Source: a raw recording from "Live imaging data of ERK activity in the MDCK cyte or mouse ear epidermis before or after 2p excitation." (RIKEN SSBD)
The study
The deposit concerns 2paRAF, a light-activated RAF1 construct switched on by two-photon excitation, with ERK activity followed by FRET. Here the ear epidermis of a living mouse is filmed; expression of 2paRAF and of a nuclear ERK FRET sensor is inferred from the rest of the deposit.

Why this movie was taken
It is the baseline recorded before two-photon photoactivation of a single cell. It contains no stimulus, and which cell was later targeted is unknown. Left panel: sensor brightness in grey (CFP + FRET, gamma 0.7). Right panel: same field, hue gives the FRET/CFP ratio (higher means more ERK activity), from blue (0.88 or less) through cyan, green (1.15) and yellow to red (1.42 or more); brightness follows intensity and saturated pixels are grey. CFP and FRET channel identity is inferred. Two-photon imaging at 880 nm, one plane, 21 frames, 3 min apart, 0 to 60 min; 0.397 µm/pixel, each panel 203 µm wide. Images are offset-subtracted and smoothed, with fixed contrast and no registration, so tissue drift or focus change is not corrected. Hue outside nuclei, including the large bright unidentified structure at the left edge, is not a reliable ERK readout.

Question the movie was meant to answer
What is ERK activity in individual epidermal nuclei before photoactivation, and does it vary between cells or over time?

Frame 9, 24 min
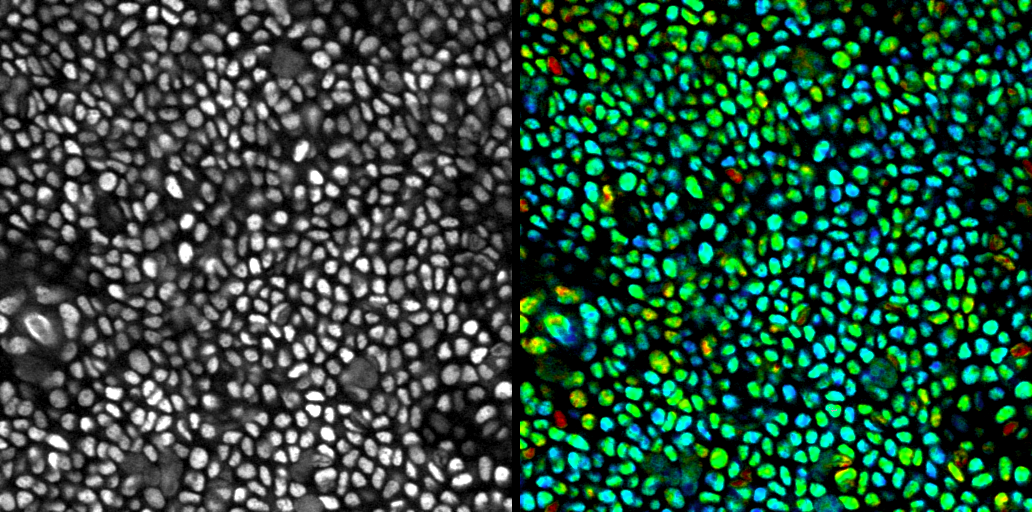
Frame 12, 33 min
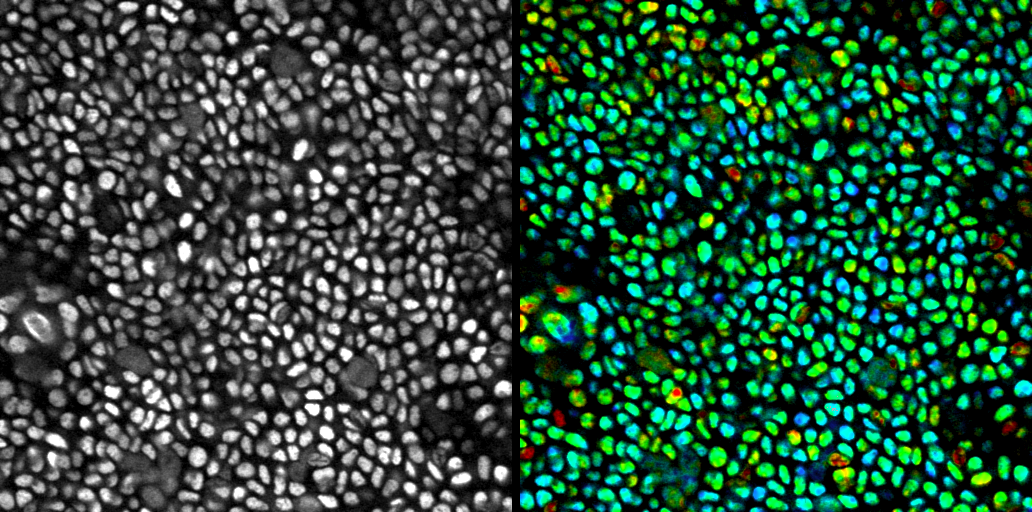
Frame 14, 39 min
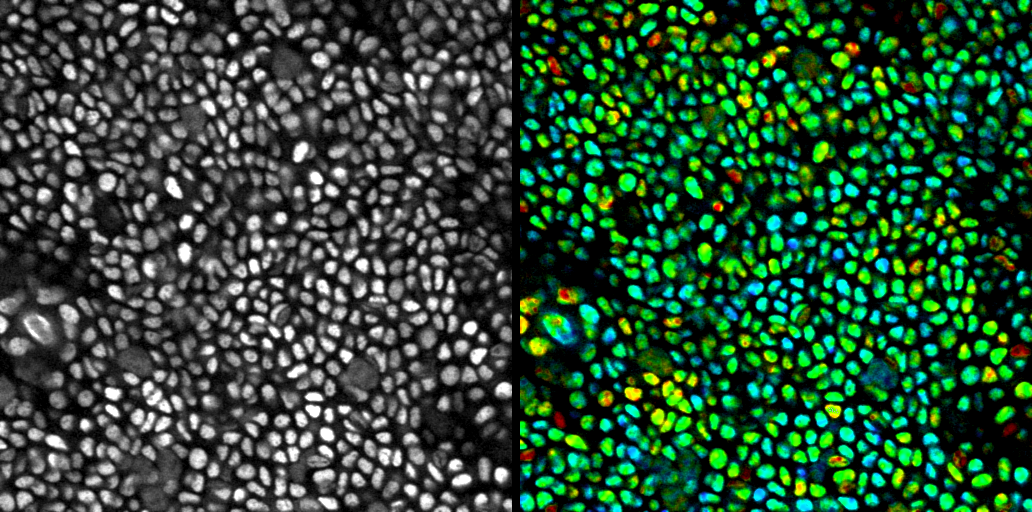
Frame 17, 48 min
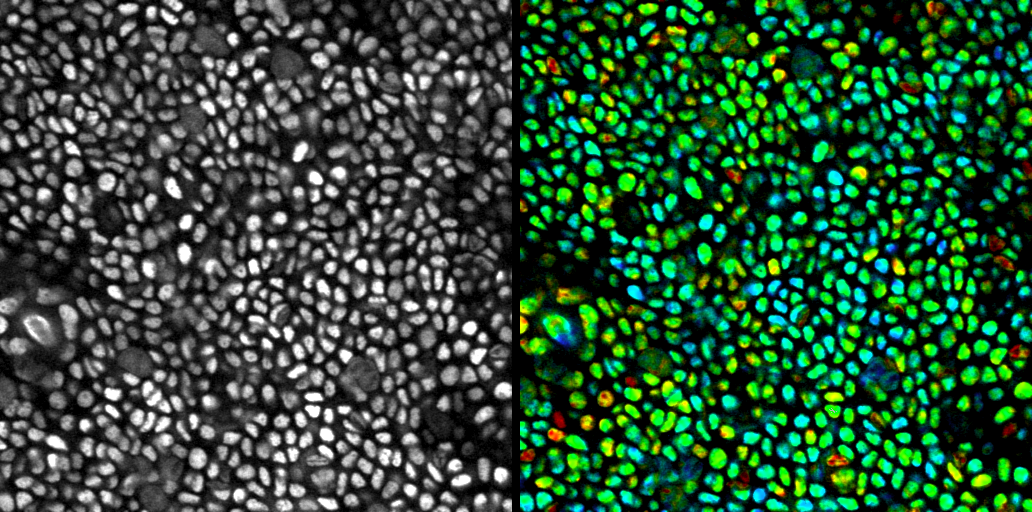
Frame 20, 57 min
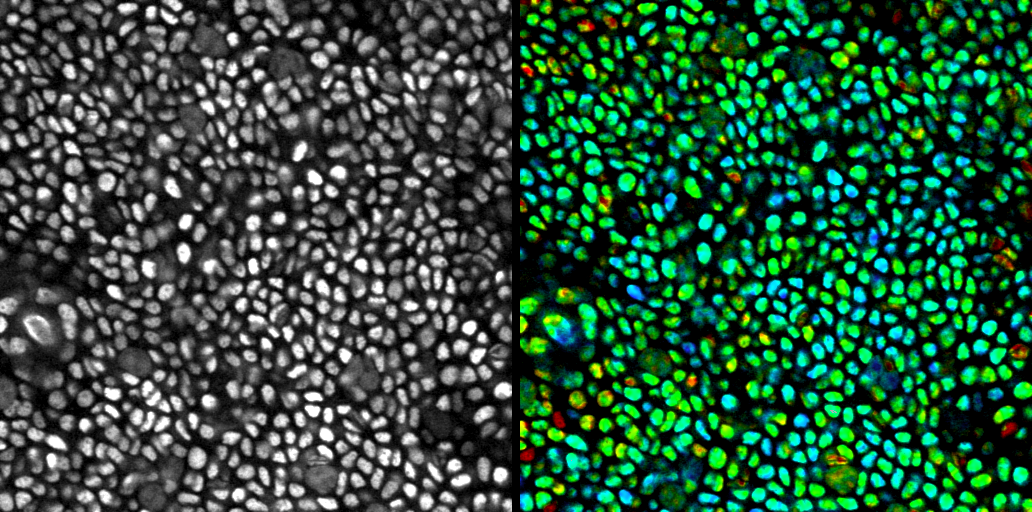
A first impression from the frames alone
Sensor ratio falls around chromosome separation while the sheet does not. Seen: pale bodies hold an intermediate ratio, then become lower around the time two dark patches or a cleft appear. The far body drops during the sheet-wide rise, so the drop is not shared. Several large nuclei end slightly high before envelope loss. Established: EKAREV-type sensors can be phosphorylated by CDK1, and CDK1 is switched off at anaphase. Inference: the ratio may follow CDK1 through mitosis and so serve as an unplanned anaphase marker. It would also contaminate ERK readings in G2/M cells. Ratios outside nuclei are weak evidence.

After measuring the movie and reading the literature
ERK sensor signal drops as skin cells divide
In one movie of living mouse ear skin, the ERK sensor reading fell in all seven dividing cells whose chromosome separation could be timed, and not clearly in four that stayed undivided; loss of the division kinase CDK1 is the likeliest but untested cause.

What cannot be tested here comes first. The cause of the drop needs a phospho-dead sensor or acute MEK versus CDK1 inhibition, and neither exists in this deposit. Replication between animals is also untested: the one other movie shows no scoreable division.

What is seen is solid for one movie. The pale bodies are dividing keratinocytes. In 7 of 7 whose chromosome separation I could stage, including the three the first reader named, the ratio falls, by 0.090 on average while the sheet moved +0.012. A fit blind to staging finds a step of -0.065 to -0.127 in each; four cells held in a metaphase-like state show none comparable (-0.054 to +0.027, poor fits). ROI size, one-frame staging shifts and a null from fixed sites leave the mean intact.

Image handling is an unlikely source. The movie is a single plane without projection, but it is smoothed and hue-coded, and raw channels are not available. Dimness is not the cause: brightness falls 1.4-2.4-fold at envelope loss while the raw ratio changes by -0.009 on average. Smoothing or out-of-plane daughters could contribute where both channels brighten (I2, G1). FRET itself falls in only 3 of 7; elsewhere CFP rises faster than FRET.

Several measurements limit the reading. The step leads my visible stage in 4 of 7 cells and lags in 3, by -15 to +6 min, so the smooth curve in a check is partly an averaging product and the sensor is not an anaphase clock. Only 4 of 7 cells were clearly above the sheet beforehand. Relative to the rising sheet, 5 of 7 cells dip a little after envelope loss. One further body, I0, falls with no separation I could score. Staging was not blind, and an automatic grey measure reproduced it only in M.

The high phase is real but modest: 7 of 7 nuclei sit 0.05-0.14 above the sheet just before envelope loss.

CDK1 cross-talk remains the best inference, about 65%. It is shown for ERK-KTR and cited for an ERK FRET sensor in late G2 in PMC7615346, the nearest paper I opened, which also reports true Erk output lost just before mitosis in zebrafish. Genuine ERK loss or phosphatase activation would look the same. The source paper was not found, and Ponsioen 2021, probably the direct precedent, could not be opened.

This is a sound new instance of a known sensor limitation: cells in mitosis can distort baseline ERK maps of fast-dividing skin.

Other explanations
1. Genuine ERK activity kept to metaphase and lost around anaphase (about 20%). For: PMC4337632 discusses high ERK around G2/M. Against: the same text says ERK is low in M-phase arrest, and zebrafish mitotic erasure puts ERK off before mitosis. Not separable from CDK1 in these pixels.
2. Mitotic-exit phosphatases dephosphorylating the sensor whichever kinase wrote it (about 9% as sole cause; a likely partner of CDK1). Not separable here.
3. Low intensity or offset (about 2%). Against: a 1.4-2.4-fold intensity loss at envelope breakdown changes the raw ratio by -0.009 on average, and in C and M total intensity is nearly flat while CFP rises 5-9% and FRET changes -2 to +3%.
4. Sheet-wide change, drift, focus or bleaching (about 2%). Against: sheet +0.012; drift at most about 4 px; 0 of 4 metaphase-held cells show the step.
5. Bleed-in from neighbours or reforming nuclei through smoothing and optical section (about 2% as the whole cause). Plausible contributor in I2 and G1, where both channels rise 12-24%, and in D2 late; less so in C, K and M.

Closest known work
PMC7615346 (opened, passages; Wilcockson 2023, Dev Cell), the nearest opened paper: CDK1 drives ERK-KTR off-target, and it cites an ERK FRET sensor (EKAREV) re-engineered to remove CDK1 recognition because CDK1-dependent readings rose in late G2. Same: the mechanism and the warning for proliferating tissue. Left as new: a FRET ratio followed through metaphase and chromosome separation in living mouse skin, 7 cells in one movie.
Ponsioen 2021, Nat Cell Biol (not opened, not found by search; known here only through PMC7615346): CDK1 response of ERK FRET sensor and KTR in colorectal cancer cells, probably the direct precedent; it may already contain mitotic traces, which would remove most of what is new.
PMC4337632 (opened, passages; Hiratsuka 2015, eLife): ERK FRET in mouse ear epidermis, ERK bursts tied to G2/M; no anaphase-aligned ratio in the passages read.
PMC7395546 (opened, passages): EKAR-EVnls and a phospho-dead TA control in human keratinocytes; no mitotic alignment in the passages read.
PMC12706509 (opened, passages): EKAREN5-gl; no mitotic result in the passages read.
PMC3926607 and PMC12008674 (abstracts only, not opened): EKAR optimisation; gradual CDK1 activation in G2.

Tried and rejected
Low-intensity bias: rejected. Drift or sheet-wide change: rejected. Large nuclei simply reading higher: only +0.01-0.02 for large nuclei against about +0.10 for pre-mitotic ones. A ratio rise on approach to envelope loss: seen in 3 of 5 testable cells (B, F, E), not in I1 or Gb, so not claimed. A fall that always starts before visible separation: dropped, since the fitted step leads in 4 of 7 and lags in 3 of 7. Automatic grey staging: failed to reproduce most manual stages. Repetition in the second movie: no divisions found. Excluded bodies: H and J (no baseline; J fits, H does not clearly), I0 (falls, unstaged), Gb (few mitotic frames, bright neighbour), N (unclear).

